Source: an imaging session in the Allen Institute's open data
# Busiest when there is little to see: inhibitory cells in the upper layers of one mouse's visual cortex

Inhibition is often pictured as a brake that presses harder as input grows. In this patch of primary visual cortex, only one inhibitory neuron in nine behaved that way. Three quarters became less active as a striped pattern gained contrast, and as a group they were far more active in front of a blank screen than in front of strong stripes.

The same network had a second habit. When the mouse sat still, a steadily drifting pattern could set it pulsing four to six times a second. The pulsing all but vanished during running, and two of the four stripe orientations provoked it more than four times as often as the other two.

## The cells and the experiment

Cortical inhibitory neurons fall into a few families. Parvalbumin (PV) cells inhibit the cell bodies of excitatory neurons and usually track their firing. Somatostatin (SST) cells inhibit dendrites, and also most other kinds of inhibitory cell. VIP cells mainly inhibit SST cells (Pfeffer et al., 2013, as summarised by Dipoppa et al., 2018). Further families, including neurogliaform cells, are common near the surface.

In this adult male mouse, all these families were targeted with the calcium indicator jGCaMP8s. The recording cannot tell them apart, so any family name attached to a cell below is a guess. It followed 508 cell bodies, each counted once, at eight depths from 40 to 322 µm in a column 400 µm wide. That runs from layer 1 to about the bottom of layer 2/3.

The mouse had no task. For an hour it stood on a disc, its head fixed under the microscope, and watched 1,094 drifting gratings, each shown for 2 s with 1 s of grey between. They moved in eight directions. Some blocks varied contrast from 5 to 80% at a drift rate of one cycle per second (1 Hz). Others varied drift rate from 1 to 15 Hz at 80% contrast. Six minutes of grey screen divided the session. The logged stimulus times were 20 s early and have been shifted to match.

The mouse ran during 224 gratings. During 489 it was still, meaning that the disc had also been at rest for at least 5 s beforehand. Activity is given as the percentage rise in fluorescence over a cell's baseline (ΔF/F), and differences are given in percentage points.

## 1. Contrast quiets a majority and recruits a deeper minority

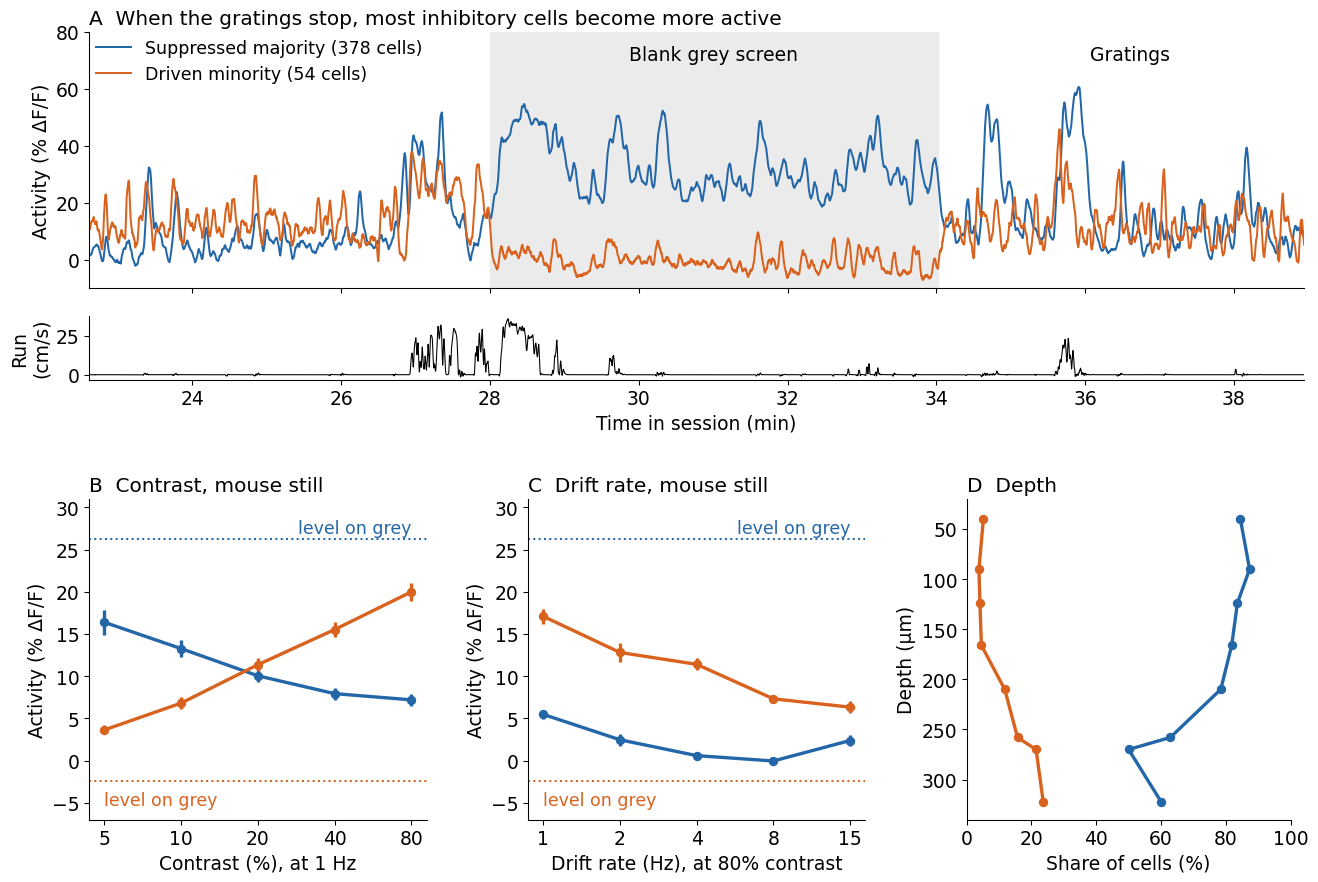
Responses fell significantly with contrast in 378 cells (74%) and rose in 54 (11%). I will call these the majority and the minority. In the still mouse, the majority averaged 26% ΔF/F on the long grey screen, 16% during the faintest gratings and 7% during the strongest. The minority went the other way, from −2% to 4% to 20%. Four in five of all cells were more active on grey than during 80% gratings, taking all drift rates together.

The minority made up 4% of cells down to 166 µm and 20% at 258 µm and below. Over the same range the majority shrank from 84% to 58%.

The split was stable. Of 294 cells that fell with contrast in the first half of the session, 293 had a falling slope in the second. Running did not vary with contrast, and still trials alone gave 332 falling and 43 rising cells. Subtracting all the glow of the neuropil, the surrounding mesh of axons and dendrites, left 354 and 60.

The majority did brighten during 5% gratings, by 6.5 points. But it also brightened by 4 points on the few occasions when a grating was simply left out, and the two rises could not be told apart. Much of this rise may be recovery from earlier strong patterns. When one 5% grating followed another, the majority reached 25%, about its level on grey. Faint stripes did register, however, since a quarter of majority cells were tuned to their direction.

Other work shows that VIP cells favour low contrast and SST cells high contrast (Millman et al., 2020), so the minority are plausibly SST cells. The surprise is the size of the majority, which is probably too large to be VIP cells alone. With briefer, finer gratings, Bugeon et al. (2022) found that most inhibitory families were predominantly excited. My guess is that these coarse, sustained gratings recruit SST cells strongly enough to hold down several other families at once.

## 2. Fast motion turns down both groups

If the minority alone silenced the majority, the majority should recover whenever the minority weakens. It did not. As drift rose from 1 to 8 Hz, the minority fell from 17% to 7% ΔF/F, still above its level on grey. The majority also fell, from 5.5% to zero. Thirty-seven of the 54 minority cells preferred the slowest drift.

An 8 Hz grating pushed 418 cells (82%) below their level of a moment before, when many were rebounding from the previous grating, and raised only 29. Half of the majority's fall was complete in 0.5 s, which is quick for dimming caused by blood flow. When a 15 Hz grating ended, 185 cells overshot their earlier level within a second.

Fast gratings therefore seem to act by a second route. They may withdraw excitation from the upper layers, or recruit inhibitory cells below the imaged depth. A few imaged cells could also contribute, since ten of the minority preferred 8 or 15 Hz.

## 3. In the still mouse, gratings set off a 4–6 Hz rhythm

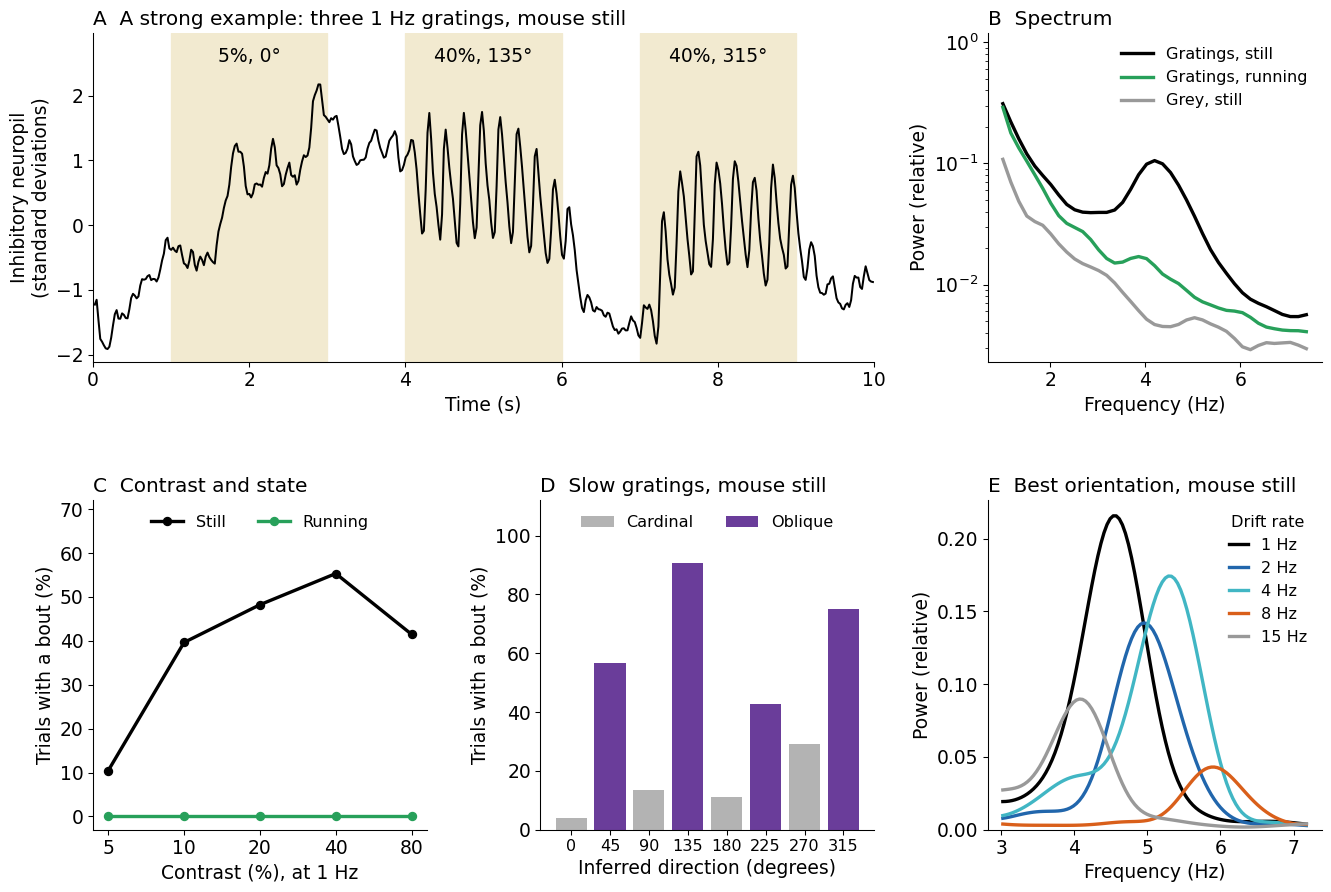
The inhibitory neuropil broke into 281 bouts of oscillation between about 3 and 5.5 Hz, counting only stretches of about three cycles or more. The median bout ran at 4.3 Hz and lasted 1.2 s. Half began as a grating appeared.

In this session the rhythm needed both stillness and a stimulus. It accompanied 31% of still trials but only 2 of the 224 running trials. No bout occurred in the six minutes of grey, although the mouse was still for half of that time. In the still mouse, power near 4.3 Hz was about 20 times greater during grating blocks than on grey.

The stimulus did not supply the beat, but it adjusted the pace. Gratings drifting at 1 Hz produced the rhythm readily, on 10% of still trials at the lowest contrast and on 55% at 40% contrast. Contrast sped it up, from 4.1 Hz at 10% contrast to 4.5 Hz at 80%. So did faster drift. With the most effective stripe orientation, the beat rose from 4.5 Hz at 1 Hz drift to 5.3 Hz at 4 Hz drift. At 8 Hz drift a weaker version ran at 5.9 Hz, too fast to be among the bouts counted above. At 15 Hz drift it dropped back to about 4.1 Hz.

Cell bodies took part. With the neuropil fully subtracted, 217 cells still pulsed in step with the rhythm seen at other depths, and only 6 pulsed against it. Movement of the tissue should have brightened some cells while dimming others. The two groups, opposed in their response to contrast, rose and fell together here, with the minority roughly 15–25 ms behind. On trials with a bout, the minority's response was a quarter to a half smaller, depending on the baseline used, than on other trials of the same contrast and direction.

A similar 3–5 Hz rhythm is known from electrical recordings, where it reduces visual responsiveness (Einstein et al., 2017). It has been tied to the loop between thalamus and cortex (Nestvogel and McCormick, 2022), although its origin is debated. The shared phase seen here suggests that both groups follow a common excitation that comes and goes, and that they do not make the beat by taking turns.

## 4. The rhythm depends on stripe orientation

Among slow gratings of 20–80% contrast, four alternating directions triggered a bout on 74 of 109 still trials (68%). The other four did so on 14 of 92 (15%). The bias held in both halves of the session, at 70% against 12% and then 66% against 18%. It appeared at every contrast. The mouse had been still equally long before both kinds of trial, about 18 s. On trials with recent or slight movement, the bias was weak and not significant, at 27% against 19%.

The effective gratings were most likely the oblique ones, and the ineffective ones the cardinal (horizontal and vertical) ones. The figure labels them that way, but the angles are inferred from the order of the stimulus list. The dependence on orientation does not rest on that inference.

One orientation stood out, with bouts on 83% of trials. It alone sustained the faster rhythm at 8 Hz drift, on 9 of 17 still trials against none of 41 for the other three. It was also the poorest stimulus for these cells during running, when the rhythm was absent. It then raised the minority by 18 points, against 26 for the other orientations. So a guess is that the circuit rings when input arrives but the cortex fails to settle into a steady response.

That cannot be the whole explanation. The second effective orientation, with bouts on 49% of trials, drove the minority well, while the orientation with the fewest bouts raised it by only 21 points. Familiar stimuli are known to promote such rhythms (Gao et al., 2021), but this mouse's viewing history is unknown.

## 5. The majority's calcium carries a trace of the last few gratings

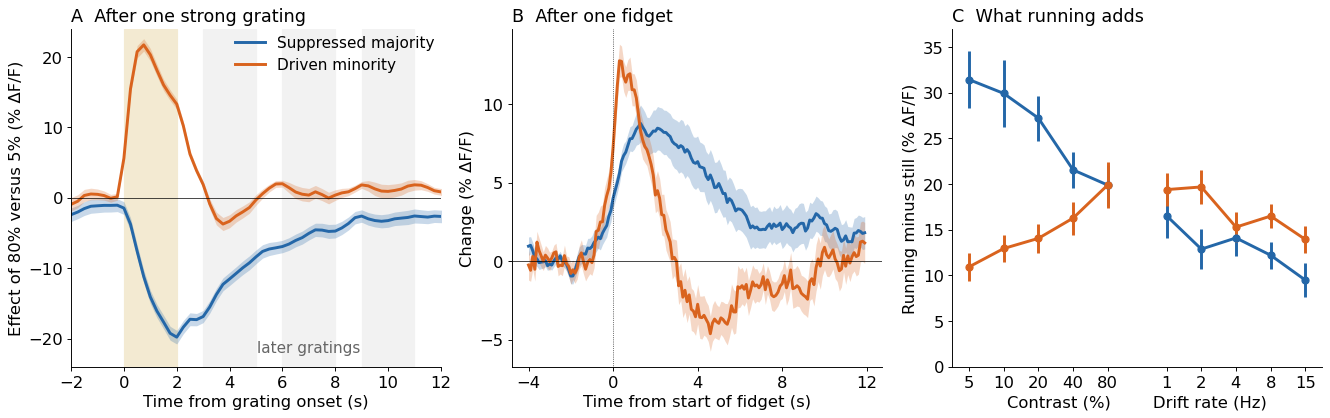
Compared with a 5% grating, an 80% grating lowered the majority's fluorescence by 16 points while it was on screen. The group was still 11 points lower during the next grating, 5 during the one after, and 3 during the third. These values allow for the other gratings and for movement. The trace faded with a time constant of about 4 s, and 321 of the 378 cells showed it on the next trial. From the majority's fluorescence during one grating, it was possible to tell on 87% of held-out trials whether the previous one had been faint or strong.

The minority mostly reported the present. It rose by 18 points during the strong grating, was 3 points lower during the next, and showed nothing by the one after.

How much of the majority's trace reflects firing is uncertain. Spiking events estimated from the fluorescence kept less than a fifth of the effect into the next trial, so slow clearance of calcium may account for much of it. On the other hand, cells whose fluorescence could fall fastest kept as much of the trace as the slowest cells. Adaptation to contrast in the cells' excitatory inputs would explain any part that does reflect firing, but that is a guess.

## 6. Movement lifts both groups, on different terms

Running raised activity in 447 cells (88%) and lowered it in 19. What it added depended on the screen. The majority gained 31 points at 5% contrast, 20 at 80%, and about 10 during the fastest gratings. The minority gained 11 points at 5% contrast and 20 at 80%. Across contrasts, running thus gave each group most where that group was already strong. The grey screen, with under a minute of running, fitted this pattern only in part. The minority gained just 5 points there, but the majority, already very active, gained only 20.

Vision could outweigh movement. In a mouse running in front of 8 or 15 Hz gratings, 73% of majority cells were less active than in the same mouse sitting before a blank screen.

Even a fidget mattered. On 42 occasions the resting mouse shifted the disc for about a second, by a median of 1.6 cm. The minority jumped by 13 points and peaked after 0.3 s. Between 3 and 6 s it sat 3 points below its starting level. The majority peaked later, at 1.3 s, and had lost only half of its 9-point rise by about 5 s. The minority's early burst also followed the nine movement onsets on the grey screen, so it does not need a grating. The later dip was not evident there.

In the simplest textbook circuit, movement excites VIP cells, which silence SST cells. If the minority are SST cells, only their late dip fits that account. Their first response to movement was excitation, and sustained running strengthened their visual responses. This agrees with Dipoppa et al. (2018), who found that running increases SST responses to large stimuli. A fast excitation of both groups, followed by slower inhibition of the minority by part of the majority, would produce the sequence seen here.

## 7. The few describe direction better, and both groups report running

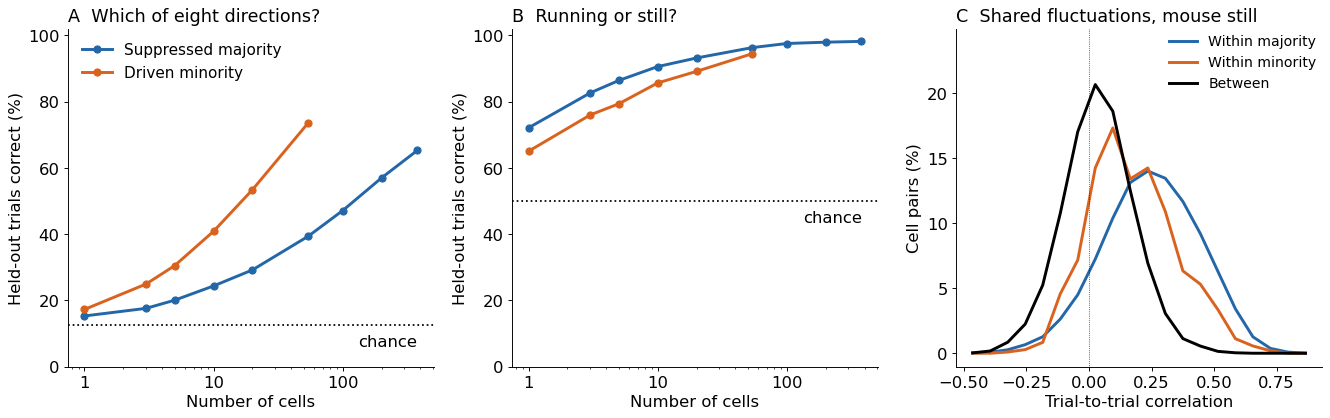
The 54 minority cells identified which of eight directions a strong, slow grating moved in on 74% of held-out trials, where chance is 12.5%. The same number of majority cells managed 39%, and all 378 together reached 65%. The whole population scored 78%, and 62 of its 73 errors named the exactly opposite direction. These cells nearly always had the orientation right.

Accuracy was 97% during running and 75% during stillness. Among still trials it was 61% with a bout of the rhythm and 85% without. Bouts favour certain orientations, however, and allowing for that shrank the gap to 15 ± 9 points, too uncertain to show that the rhythm itself harms the code.

Behaviour could be read from a handful of cells in either group. Ten majority cells told running from stillness with 91% accuracy, and ten minority cells with 86%. One population-wide fluctuation accounted for 41% of the trial-to-trial variation in responses to identical gratings, against 2% when cells were shuffled in time. It followed running speed, with a correlation of 0.67. Yet a shared fluctuation still accounted for 25% in the motionless mouse, probably reflecting changes in arousal that the disc does not register.

In stillness the two groups fluctuated almost independently from trial to trial. Pairs of cells at different depths had a mean correlation of 0.25 within the majority, 0.17 within the minority and 0.04 between groups. Subtracting all the neuropil roughly halved the values within groups but kept the pattern. For 38 of the 54 minority cells, the best-correlated partner at another depth was also a minority cell. Distance mattered little: majority pairs correlated at 0.27 when less than 50 µm apart sideways and at 0.22 beyond 300 µm.

My guess is that the groups listen to partly different inputs, with the minority pooling tuned excitatory neurons and the majority leaning more on a broad signal of state. The correlation between them was not clearly negative, so any mutual inhibition was weak or was cancelled by shared drive.

## What this session adds

In this mouse, a stronger stimulus changed which inhibitory cells were active. A blank or faint screen favoured a large population that was most dominant near the surface. Strong, slow patterns shifted activity to a small, deeper and better-tuned one. Faster drift lowered both and running lifted both, and in a resting animal certain orientations made both pulse together.

This is one hour in one animal, with no record of pupil size or of excitatory cells. Active cells are easier to find, so the proportions may not hold for all inhibitory neurons. The majority is defined by one shared property and almost certainly mixes several families. Calcium in cell bodies also does not measure the inhibition that targets receive, and it may under-report fast-firing PV cells. The link between orientation and the rhythm is the least expected result, and the one that most needs repeating in other mice.

